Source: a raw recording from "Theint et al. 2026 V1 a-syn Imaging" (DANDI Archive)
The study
Lewy body dementias involve alpha-synuclein aggregates in cortical neurons and impaired visual perception. Thy1-jRGECO1a mice were injected in primary visual cortex (V1) with alpha-synuclein pre-formed fibrils, which seed aggregates, or a control solution, then imaged awake through a cranial window over the following months. The authors ask how the pathology affects spontaneous and visually evoked activity.

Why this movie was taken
It is one of many recordings, this one of spontaneous activity in front of a black screen, 4 months after injection. The file does not say which injection this mouse received. Two-photon imaging of upper-layer V1 in an awake, head-fixed mouse; depth not given. jRGECO1a brightens in neurons and their processes when they fire; it does not report aggregates. Left: fluorescence. Right: rise above baseline (dF/F against each pixel's 30th percentile in this clip), black 0% to white +95%; faint flickering grain is photon noise. Pixels 1.1 µm. Clip 0 to 59.6 s, 150 frames about 0.4 s apart, each averaging 4 raw frames (10 Hz), from raw frames 224-823 of 3000. Frames were rigidly aligned and smoothed; motion in depth remains and bleaching is uncorrected. Orientation may be rotated or mirrored.

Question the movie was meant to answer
Without visual stimulation, which neurons or processes change in brightness, when, and how are those changes distributed across the field?

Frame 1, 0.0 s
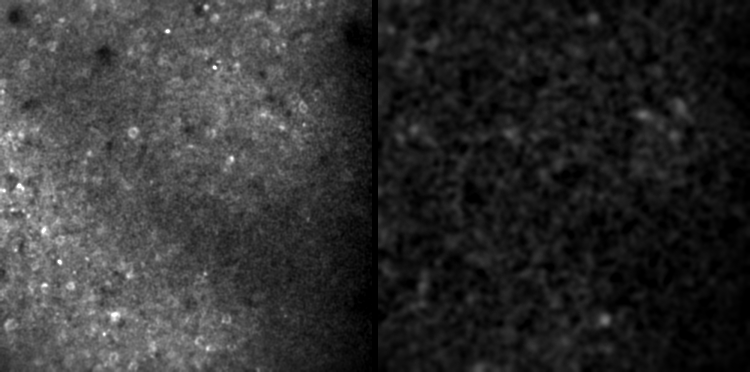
This is upper-layer V1 in an awake mouse, where excitatory neurons, the main Thy1-expressing cells, sit in a dense neuropil of dendrites and axons. When a neuron spikes, voltage-gated channels admit calcium, which binds jRGECO1a and brightens it. The signal then fades quickly: its half-decay in V1 is about 0.11-0.18 s in Thy1-jRGECO1a lines (PMC6181368) and about 0.39 s after viral expression (PMC4846379). A 0.4 s frame therefore blurs single spikes into bursts, and a burst that stops can be largely gone one frame later. Many somata appear as rings because the indicator is largely excluded from the nucleus. The haze between them is neuropil, and the round dark gaps are probably blood vessels. Small, intensely bright spots that barely register in dF/F are not firing strongly now; some may be indicator accumulated in lysosomes, as known for jRGECO1a (PMC4846379), and they should not be read as synuclein aggregates.

With only a black screen, activity must come from recurrent cortical circuits, thalamic input and behavioural state. The recording asks which neurons join in, and whether they fire alone or together.

At this moment the network is nearly quiet. Only a few weak, soma-sized patches rise above baseline, including a loose group of three or so neighbours and one isolated spot, which probably mark low-level firing or decaying calcium from earlier spikes. The neuropil is faint and even across the field.

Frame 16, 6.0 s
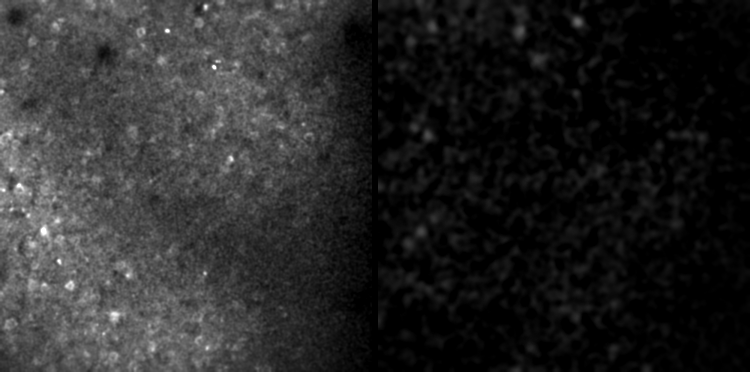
Neurons are firing sparsely, mostly one or a few at a time rather than as a synchronized population. Around 0.8 s one mid-field neuron flares far above its neighbours, probably from a burst of spikes, and is near baseline by 1.6 s, as expected once calcium is cleared and the indicator releases it. The lower-left soma that is already bright at rest rises with it and peaks at 1.2 s, when an upper-left neuron also flares and stays bright at 1.6 s. So at least one of the intensely bright structures is an active cell.

Other scattered somata then brighten modestly, with none dominating from 2 to 5 s. One neuron near the top rises at 4.8 s and flares strongly at 5.6 s beside a second, equally strong near-top neuron, while a bottom-edge cell and the upper-left neuron brighten too. Both near-top cells are weak again by 6.0 s. A group this brief and small does not establish an ensemble.

The neuropil is faintly raised across the field at 1.2, 3.2 and 5.6 s and lower at 4.0 and 6.0 s, which probably reflects changing synaptic drive to dendrites and axons. The resting rings keep much the same pattern at 1.2 and 3.2 s, so a depth shift is not needed to explain those rises.

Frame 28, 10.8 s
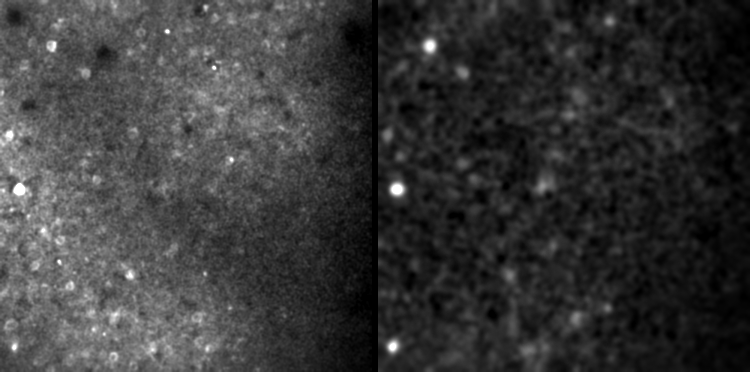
Firing moves from one neuron to another until about 9 s, then several cells become active together. A neuron near the top flares at 6.8 s, a cell right of centre at 7.6 s, a bottom-edge neuron at 8.0 s, and a left-edge and a top-edge soma at 8.4 s. By 9.2 s the field is almost silent. The neuropil rises slightly at 10.0 s and drops back, and at 10.4 s the left-edge neuron and one upper-left cell flare strongly over this low background. Only at 10.8 s does the neuropil rise broadly, as three widely separated neurons on the left side are very bright (the left-edge one, a second upper-left one and one in the lower-left corner) and several others brighten weakly.

The left-edge neuron is the same one that rose at 8.4 s and fell back, so it fired in separate bursts, the second much larger. It leads the joint rise by about 0.4 s, which does not show that it triggered it. The joint rise probably reflects shared synaptic drive. Arousal or movement could supply it, although in darkness locomotion engages fewer V1 excitatory neurons than during visual stimulation (28% versus 47%; PMC5030095). The resting rings change at 10.8 s, so a depth shift may add to the diffuse rise and to some weak somata. It cannot easily explain the left-edge flare, which began while the rings were still steady.

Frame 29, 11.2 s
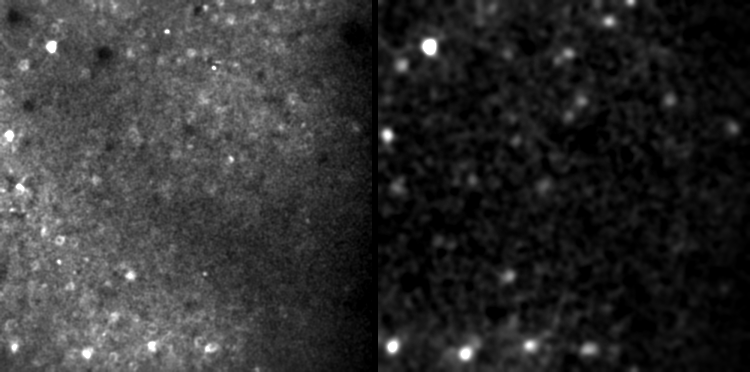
More neurons join the joint episode, while the diffuse neuropil signal drops back. The upper-left neuron brightens further and the lower-left one stays high, so both are probably still spiking. A second left-edge neuron now flares, as do three cells along the lower edge near the lower-left one, and several cells in the upper half rise modestly. Widely spaced neurons are therefore active within about a second of each other, which suggests shared recurrent or state-related drive.

The original left-edge flare almost vanishes within 0.4 s. A burst that stopped could fade this fast, since the half-decay in Thy1-jRGECO1a mice is under 0.2 s (PMC6181368). Here, however, the rounded soma is also replaced by angular fragments, and nearby resting rings blur or disappear, so tissue movement probably carried the cell partly out of focus as well. That affects how its flare ended, not the evidence that it fired. The same movement may account for part of the neuropil drop and some of the fainter new somata.

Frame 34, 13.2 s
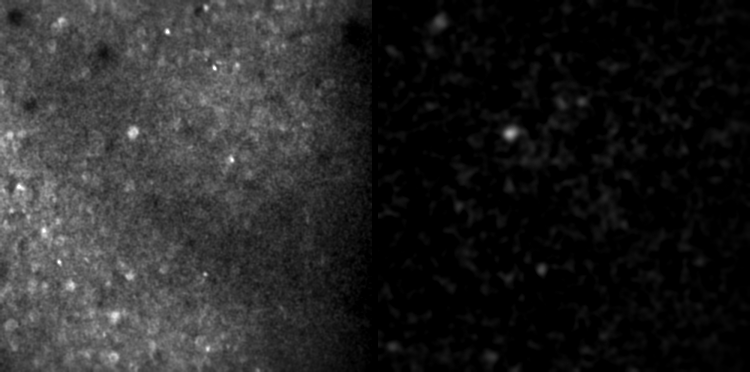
The joint episode winds down cell by cell, and the network returns to sparse firing. The upper-left neuron stays very bright through 12.0 s, falls sharply by 12.4 s and is near baseline by 13.2 s. The second left-edge neuron fades over about a second from 11.2 s, and the lower-left cell declines with a small rebound at 12.4 s. Fades this gradual are slower than the indicator's own decay (half-decay under 0.2 s in Thy1 lines; PMC6181368), so these neurons probably kept spiking at a falling rate rather than stopping at once. Tissue movement alone explains such tapering less well.

The cells along the lower edge do not share one time course: one remains strong until 12.0 s after its neighbours have faded, and another brightens at the very edge from 11.6 s. The shared drive was therefore probably loose, with each neuron spiking for a different time. The neuropil is faintly raised at 11.6 s, somewhat more in the upper half, then falls as the cells quiet.

A mid-field neuron now fires almost alone, appearing at 12.8 s and brightening by 13.2 s. Some resting rings still change sharpness, so movement in depth may contribute to the low background.

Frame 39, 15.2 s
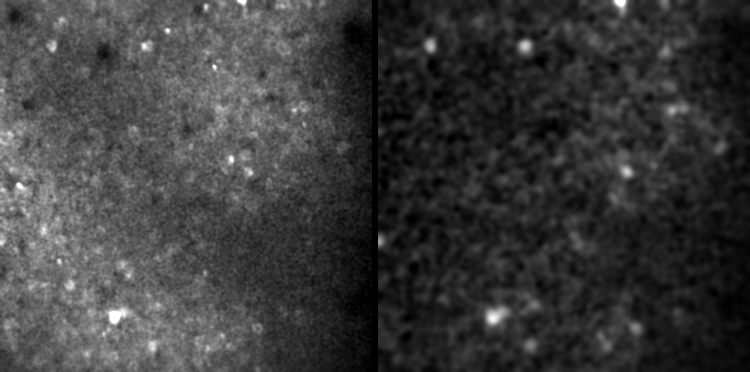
The network first continues its one-after-another firing, then recruits many neurons at once. The mid-field neuron stops by 13.6 s; its resting ring stays visible, so its brief burst probably ended rather than the cell leaving focus. The upper-left neuron and the lower-left corner neuron, the two that flared together at 10.8 s, flare together again at 13.6 s although they lie about 330 µm apart. They may share an input, though two coincidences are not enough to show it. The corner cell fades over the next second, while the upper-left one stays strong at 14.0 s, drops at 14.4 s and remains modestly raised, perhaps from renewed weaker spiking. That drop coincides with a field-wide low, so a depth shift may exaggerate it.

At 15.2 s the lower-left soma that is bright at rest flares strongly, as do a top-edge neuron and several weaker cells, mostly in the right half. The neuropil rises broadly with them, so shared synaptic drive probably returned about four seconds after the previous joint episode. Some rings also change sharpness, so movement may add to the haze, but hardly explains the strongest flares.

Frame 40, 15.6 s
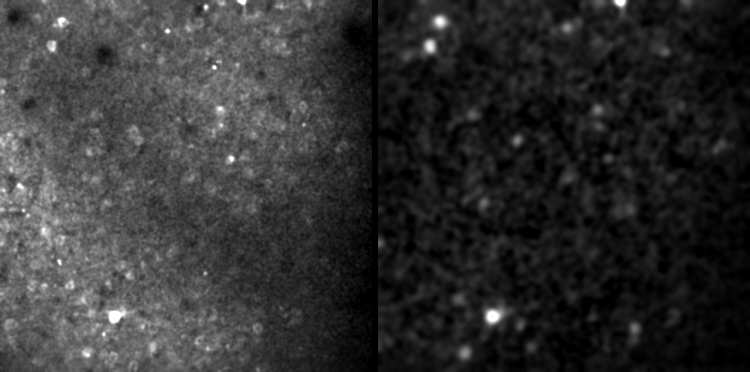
Only part of the joint episode persists. The lower-left soma, the top-edge neuron and an upper-left cell stay bright, so they are probably still spiking or still hold calcium from recent bursts. A close neighbour of that upper-left cell now flares strongly, probably with a burst of its own, and a lower-left cell near the bottom edge and a few mid-field cells rise more weakly.

The neuropil falls back within 0.4 s, and a strong cell near the top and another right of centre almost vanish. Their resting-image signals disappear too, while rings elsewhere, especially at mid-left and lower left, sharpen. This abrupt exchange suggests that the imaged plane shifted, adding to any real decline in calcium. The broad rise at 15.2 s, including the weaker right-half cells, is therefore less secure evidence of shared synaptic drive than I suggested; the persistent bright cells remain the better evidence of firing.

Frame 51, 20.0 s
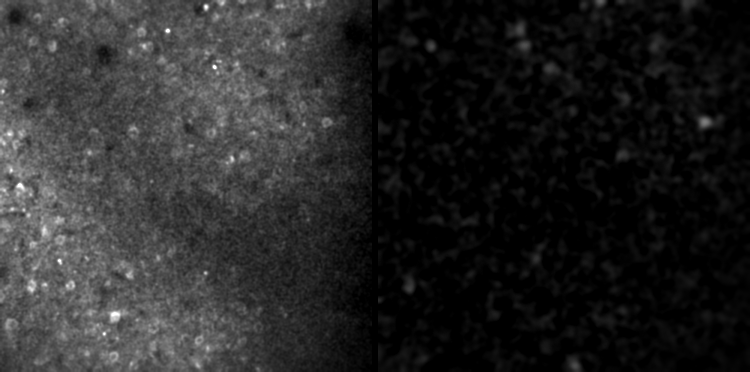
The joint episode has ended, and neurons again fire in turn, with a small, partial regrouping near 18.4 s. The lower-left soma falls to near baseline by 16.4 s while staying visible, so its burst has probably stopped. The corner neuron brightens once more at 16.4 s while the upper-left neuron is still raised. Of the two upper-left neighbours, the one that was already active fades along with its partner, then flares without it at 19.2 s and is weak by 20.0 s. The pair therefore does not always fire together.

Between these events, a lower-edge neuron is raised at 17.2 s, and an upper-right cell goes from faint to strong at 17.6 s and is quiet by 18.4 s. At 18.4 s, a left-edge neuron, a lower mid-field cell and several weaker cells, including the mid-field ringed neuron, are active over slightly raised neuropil, possibly reflecting modest shared drive. The ringed neuron is visible before and after it brightens, which favours firing over a depth shift, and the left-edge cell stays bright through 19.2 s, probably from continued spiking.

At 19.6 s a neuron near the top flares strongly. By 20.0 s the network is nearly silent except for one right-side neuron.

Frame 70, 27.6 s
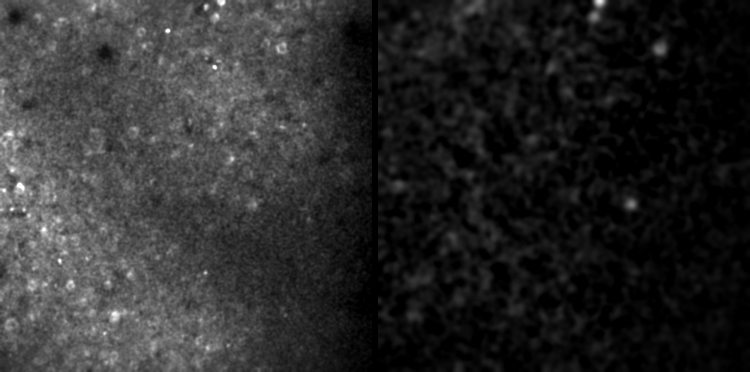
The network keeps passing firing from cell to cell, but the neuropil and the somata rise somewhat independently. The resting-bright lower-left soma fires a third strong burst at 20.4 s. At 20.8 s a lower-edge neuron and the near-top neuron flare strongly. An upper-left neuron close to the edge and two left-edge neurons rise together at 21.2 s, and the upper-left one peaks almost alone at 21.6 s. The resting-bright soma shows weaker rises at 22.4 and 23.6 s, with near silence at 22.8 s between them.

At 24.0 s the neuropil rises, most in the upper left, with only modest somatic signals. At 24.4 s one of the two upper-left neighbours flares strongly while its partner stays quiet. By 25.2 s the field is almost silent. A faint diffuse rise at 26.4 s has no clear active soma and strengthens at 26.8 s, when the other neighbour and the lower-left corner neuron brighten together, as they did at 10.8 and 13.6 s.

At 27.6 s the neuropil is raised mostly in the left half, yet the strongest neurons lie at the top edge and to the right. Neuropil may therefore reflect distributed input to dendrites and axons without local somatic bursts, although rings again change sharpness, so movement may contribute. The upper-right neuron's ring was faintly visible beforehand, making its flare the safer evidence of firing.

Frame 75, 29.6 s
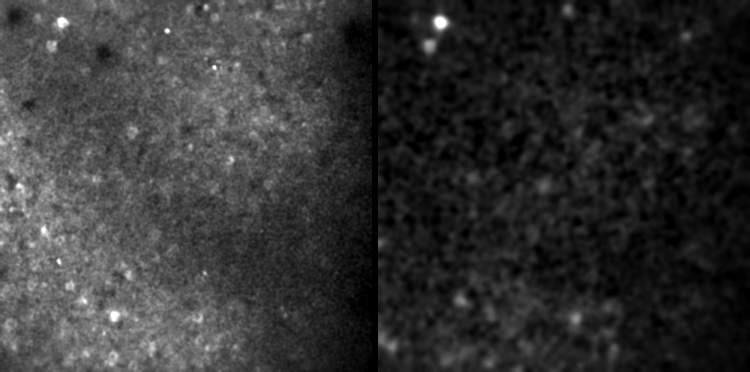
The network falls nearly silent, fires in turn for about a second, then begins another small joint rise. By 28.0 s the left-half neuropil signal and the strong top-edge and right-of-centre flares have almost gone. With a half-decay under 0.2 s in Thy1-jRGECO1a mice (PMC6181368), one 0.4 s step is enough for most of the signal to fade, so synaptic input and bursts that simply stopped can explain this; a depth shift may add to it but is not required. The upper-right neuron's ring stays visible as its signal dims, which fits a burst ending.

A lower-left neuron, separate from the resting-bright soma, stays active from 28.0 to 28.8 s and is quiet by 29.2 s, suggesting repeated spiking. Scattered cells brighten weakly at 28.8 s; one lower mid-field cell and one at the left edge strengthen at 29.2 s as the others fade.

At 29.6 s the two upper-left neighbours flare together, one much more strongly. Both were faintly visible beforehand, favouring firing. The lower-left corner neuron and other weak cells rise with them, and the neuropil brightens most toward the lower left, perhaps reflecting shared drive, though rings change too and movement could add to this.

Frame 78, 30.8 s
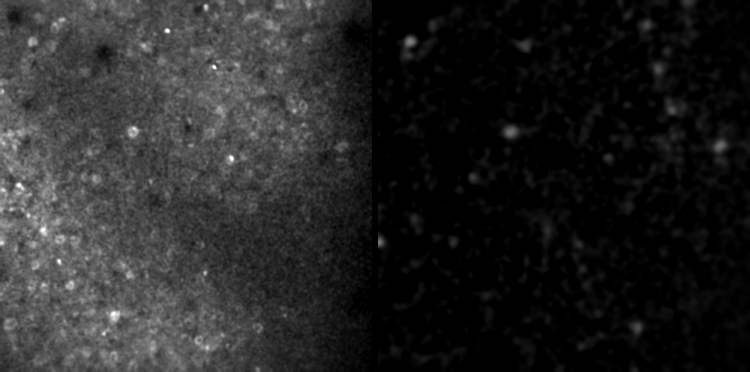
The joint rise disperses within about a second, and the network returns to firing in turn. The stronger upper-left neuron holds its signal through 30.0 s and fades over the next two frames, so its burst has probably ended. Its partner's resting image disappears by 30.4 s, while rings just beside the pair come into view and brighten. This suggests a depth shift, so those neighbours are weak evidence of new firing.

An upper-right neuron rises at 30.0 s, flares at 30.4 s and is dim by 30.8 s; rings there remain visible, favouring a brief burst. A left-edge soma is active from 30.0 s and fades by 30.8 s. The mid-field neuron, its ring visible throughout, brightens only at 30.8 s, which is good evidence of firing outside the earlier group.

The neuropil stays diffusely raised at 30.0 s, more toward the upper right, then falls to near black by 30.8 s. Waning synaptic drive could explain this, but mid-left rings sharpen simultaneously, so movement probably contributes.

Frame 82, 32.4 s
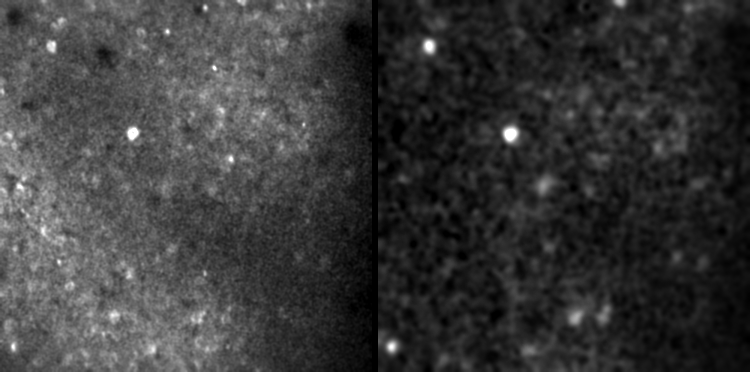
Somatic firing is nearly absent by 31.6 s, then one neuron restarts and a broader joint rise follows. The mid-field neuron fades after 30.8 s but keeps its ring, then flares at 32.0 s and brightens further by 32.4 s. Because it was in view while quiet, this is good evidence of a second, stronger burst. A cell to its upper right rises only briefly at 32.0 s.

At 32.4 s the upper-left neuron and the lower-left corner neuron flare together again, the top-edge neuron begins to rise, two lower-edge neighbours and a diffuse mid-field patch rise more weakly, and the neuropil brightens broadly. The upper-left cell's soma was visible beforehand, so its flare is probably spiking. The same two neurons, about 330 µm apart, brightened together at 10.8, 13.6, 16.4, 26.8 and 29.6 s, and the corner cell has not yet fired clearly without the other. They probably share an input, though this does not show a direct connection.

Shared synaptic drive may have returned more widely, but many mid-left and lower-left rings blur at 32.4 s, so tissue movement probably adds to the haze and weaker patches. The mid-field neuron led the rise, which does not show that it triggered it.

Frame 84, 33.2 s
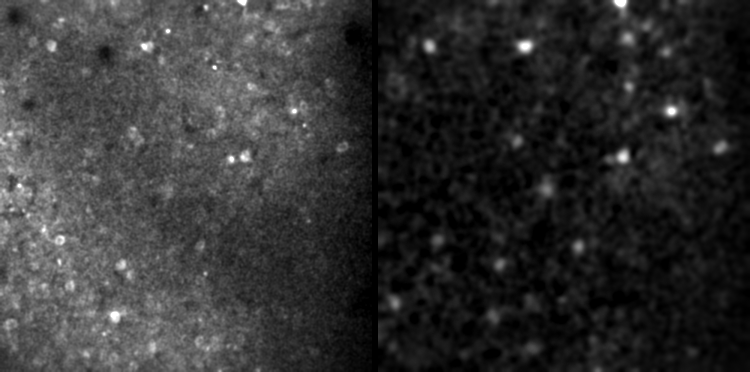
The joint episode passes from its first members to a largely different set of neurons, spread mainly over the upper and right parts of the field. The mid-field neuron drops to a weak signal by 32.8 s, while its ring is still visible. Its burst has probably ended, because a fall of this size within 0.4 s is what jRGECO1a's fast decay in Thy1 mice predicts (PMC6181368). The upper-left cell fades more slowly than that, so it probably keeps spiking at a lower rate. The lower-left corner cell is still bright at 32.8 s and gone by 33.2 s.

The top-edge neuron strengthens over successive frames, good evidence of sustained spiking. Two touching upper-right structures flare at 32.8 s; only one stays bright. At 33.2 s one neuron near the top and another right of centre flare, with weaker cells scattered widely.

The neuropil stays raised at 32.8 s, then falls as these somata appear. Drive may be waning while individual cells still fire, but several newly bright cells, including a far-right ring, were not visible before, so a depth shift probably inflates the apparent recruitment.

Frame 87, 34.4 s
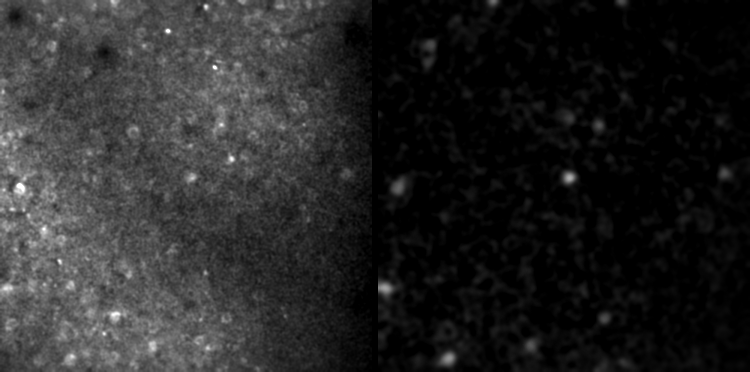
The joint episode breaks up, and firing passes to a few scattered cells as the background falls. The upper-right cell dims sharply and the strong neuron near the top nearly vanishes by 33.6 s, while the top-edge neuron stays bright and drops at 34.0 s. The right-of-centre neuron instead fades over about a second, slower than indicator decay alone, so its spiking probably tapered and its earlier flare was probably real. The far-right ring is already gone at 33.6 s, supporting the suspicion that tissue movement inflated recruitment.

The upper-left neuron, weaker at 33.2 s, peaks again at 33.6 to 34.0 s, then almost disappears. A mid-field soma, not the ringed one, rises faintly at 33.6 s, flares at 34.0 s and falls by a third or more by 34.4 s, the profile of a brief burst. A left-edge soma and a lower-edge cell hold their signals at 34.4 s despite the falling background, which favours firing.

The neuropil drops to near black only at 34.4 s. Shared drive may have waned, but a dark streak, probably a vessel, appears near the top then, so a depth shift probably exaggerates the silence.

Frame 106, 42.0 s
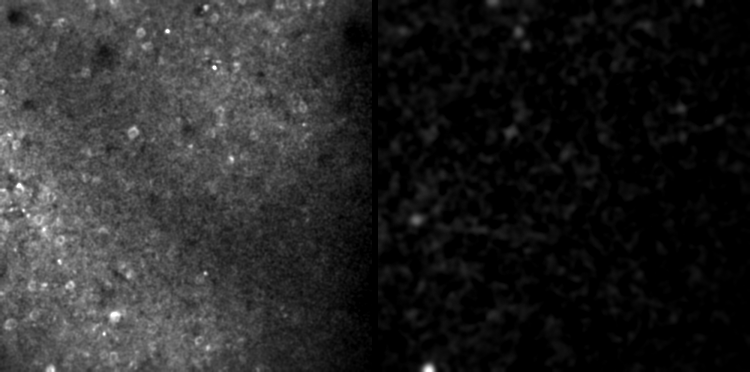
The network stays mostly quiet, with three small groups of cells firing before one neuron is left active. By 35.6 s the strong cells of the last episode are near baseline. Only a few weak somata follow, including an upper-right neuron at 36.8 s.

At 38.0 s the upper-left neuron flares and the lower-left corner neuron brightens with it, over little neuropil change and with the resting rings close to their usual pattern. This is the clearest repeat of their pairing, because neither a broad rise nor an obvious depth shift accompanies it. By 38.4 s only faint lower-left signals remain.

At 39.6 s a left-edge neuron flares strongly while the resting-bright lower-left soma, a second lower-left neuron and a few weaker lower-edge cells rise over neuropil raised mainly in the lower left. Shared synaptic drive to that region is probable, especially as the resting-bright soma was already in view. The second lower-left neuron stays bright at 40.0 s, and all have faded by 40.8 s.

At 41.2 s a neuron near the top and an upper-left cell flare over mildly raised neuropil. A bottom-edge neuron bursts from 41.6 s, when the near-top cell is still bright, and by 42.0 s it fires almost alone. The mid-field ring sharpens then, so that cell's faint rise is not good evidence of firing.

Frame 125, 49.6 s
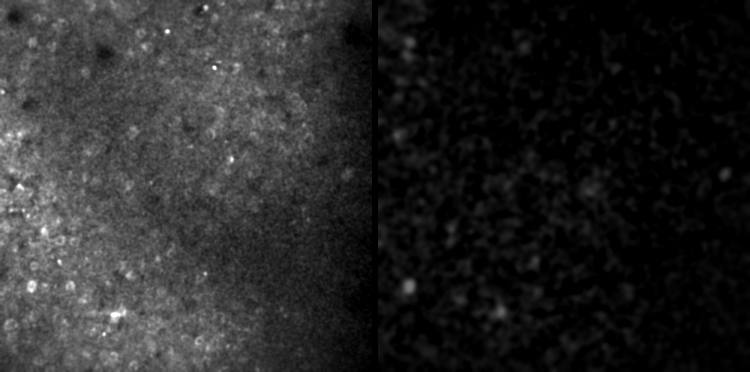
The network passes firing between scattered cells for about four seconds, then shows two short joint rises with different members. The bottom-edge burst lasts to 42.4 s. A lower-left neuron with a visible ring is active from 43.2 to 44.0 s and bursts more strongly at 46.8 s, so it fires repeatedly. A neuron near the top fires at 44.0 to 44.4 s. The mid-field ringed neuron rises alone at 45.6 s and peaks at 46.0 s as a few others brighten. Both it and the lower-left cell were in view beforehand, favouring spiking.

At 47.2 s a left-edge neuron, a second cell near the top and a right-of-centre cell lead a widespread rise over brighter neuropil, probably reflecting shared drive. At 47.6 s a bright-at-rest body at mid-left flares together with a thin process about 30 µm long, probably its dendrite, as expected when calcium enters both compartments.

By 48.0 s the field is quiet. An upper-right neuron then flares at 48.4 s, and the second near-top cell bursts again beside it at 48.8 s over mildly raised neuropil; two lower-edge cells join more weakly.

By 49.6 s most somata are quiet, but the lower-left neuron is active again. The resting rings look much as usual then, so its signal is probably firing; the bright patch beside the resting-bright soma may be an adjoining process or neighbour.

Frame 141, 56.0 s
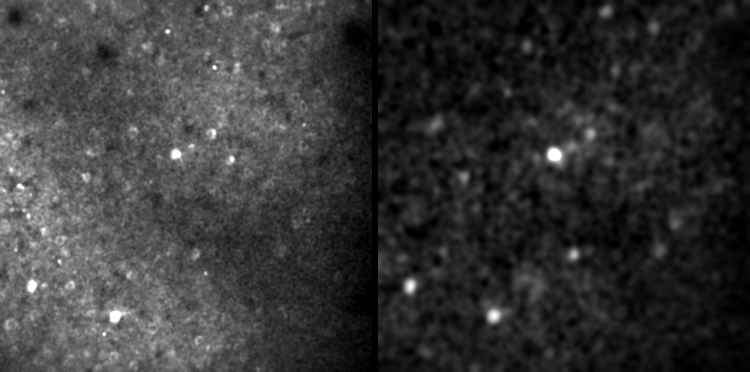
The network falls nearly silent, fires sparsely for about four seconds, then produces another joint rise. By 50.8 s the field is almost black. An upper-right neuron rises at 51.2 s, flares at 51.6 s over slightly raised neuropil and has faded by 52.0 s, as expected after a brief burst. At 54.4 s a cluster of about five cells along the top brightens together while most of the field stays dark, probably a local group. At 54.8 s a lower-left cell and a lower-edge neuron flare together while the neuropil stays low. The lower-edge ring was visible beforehand, which favours local spiking.

Both fade over the next second as a wider rise builds. At 55.6 s the neuropil brightens, the mid-field neuron that flared at 0.8 s begins to rise and a near-top cell peaks. By 56.0 s that mid-field neuron, the resting-bright soma and the lower-left neuron from 49.6 s lead a widespread rise over bright neuropil. The resting-bright soma stayed in view throughout, and the lower-left neuron's faint ring was visible in the intervening frames, so both flares are good evidence of firing. The mid-field cell was dim beforehand, but its stepwise growth over three frames fits continued spiking. Most other rings keep their pattern, so shared synaptic drive probably explains this rise better than a depth shift does.

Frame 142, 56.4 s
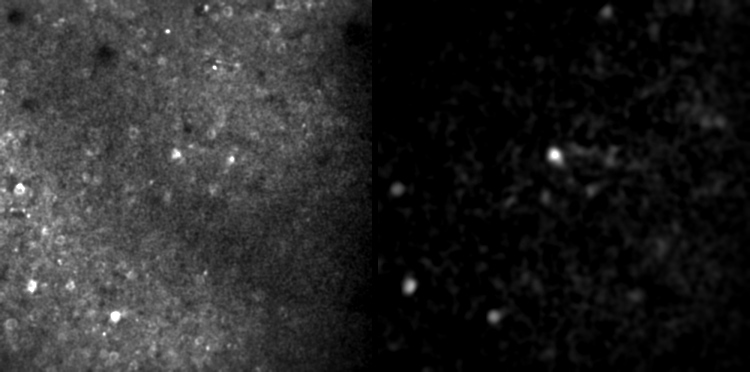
The joint rise is breaking up after 0.4 s: its strongest neurons keep signal while the neuropil and weaker members drop out. The mid-field neuron remains very bright and the lower-left cell dims only partly, so both are probably still spiking. The resting-bright soma loses about half its rise but stays in focus, so its burst has probably ended and its calcium is being cleared.

The neuropil falls from roughly +8 to +13% across the field to a few per cent, leaving faint grain on the right. The resting rings and small bright spots look much as they did in the preceding frames, so waning synaptic drive is the likelier cause. The speed is no obstacle, since jRGECO1a's half-decay in Thy1 mice is under 0.2 s (PMC6181368). A weaker lower mid-field cell loses both its rise and its resting image, making its earlier activity less certain. A left-edge soma stands out as a brighter ring as it rises modestly, which is tentative evidence of new firing. The persistence of strong cells after the neuropil has dropped shows that individual neurons can outlast the shared drive.

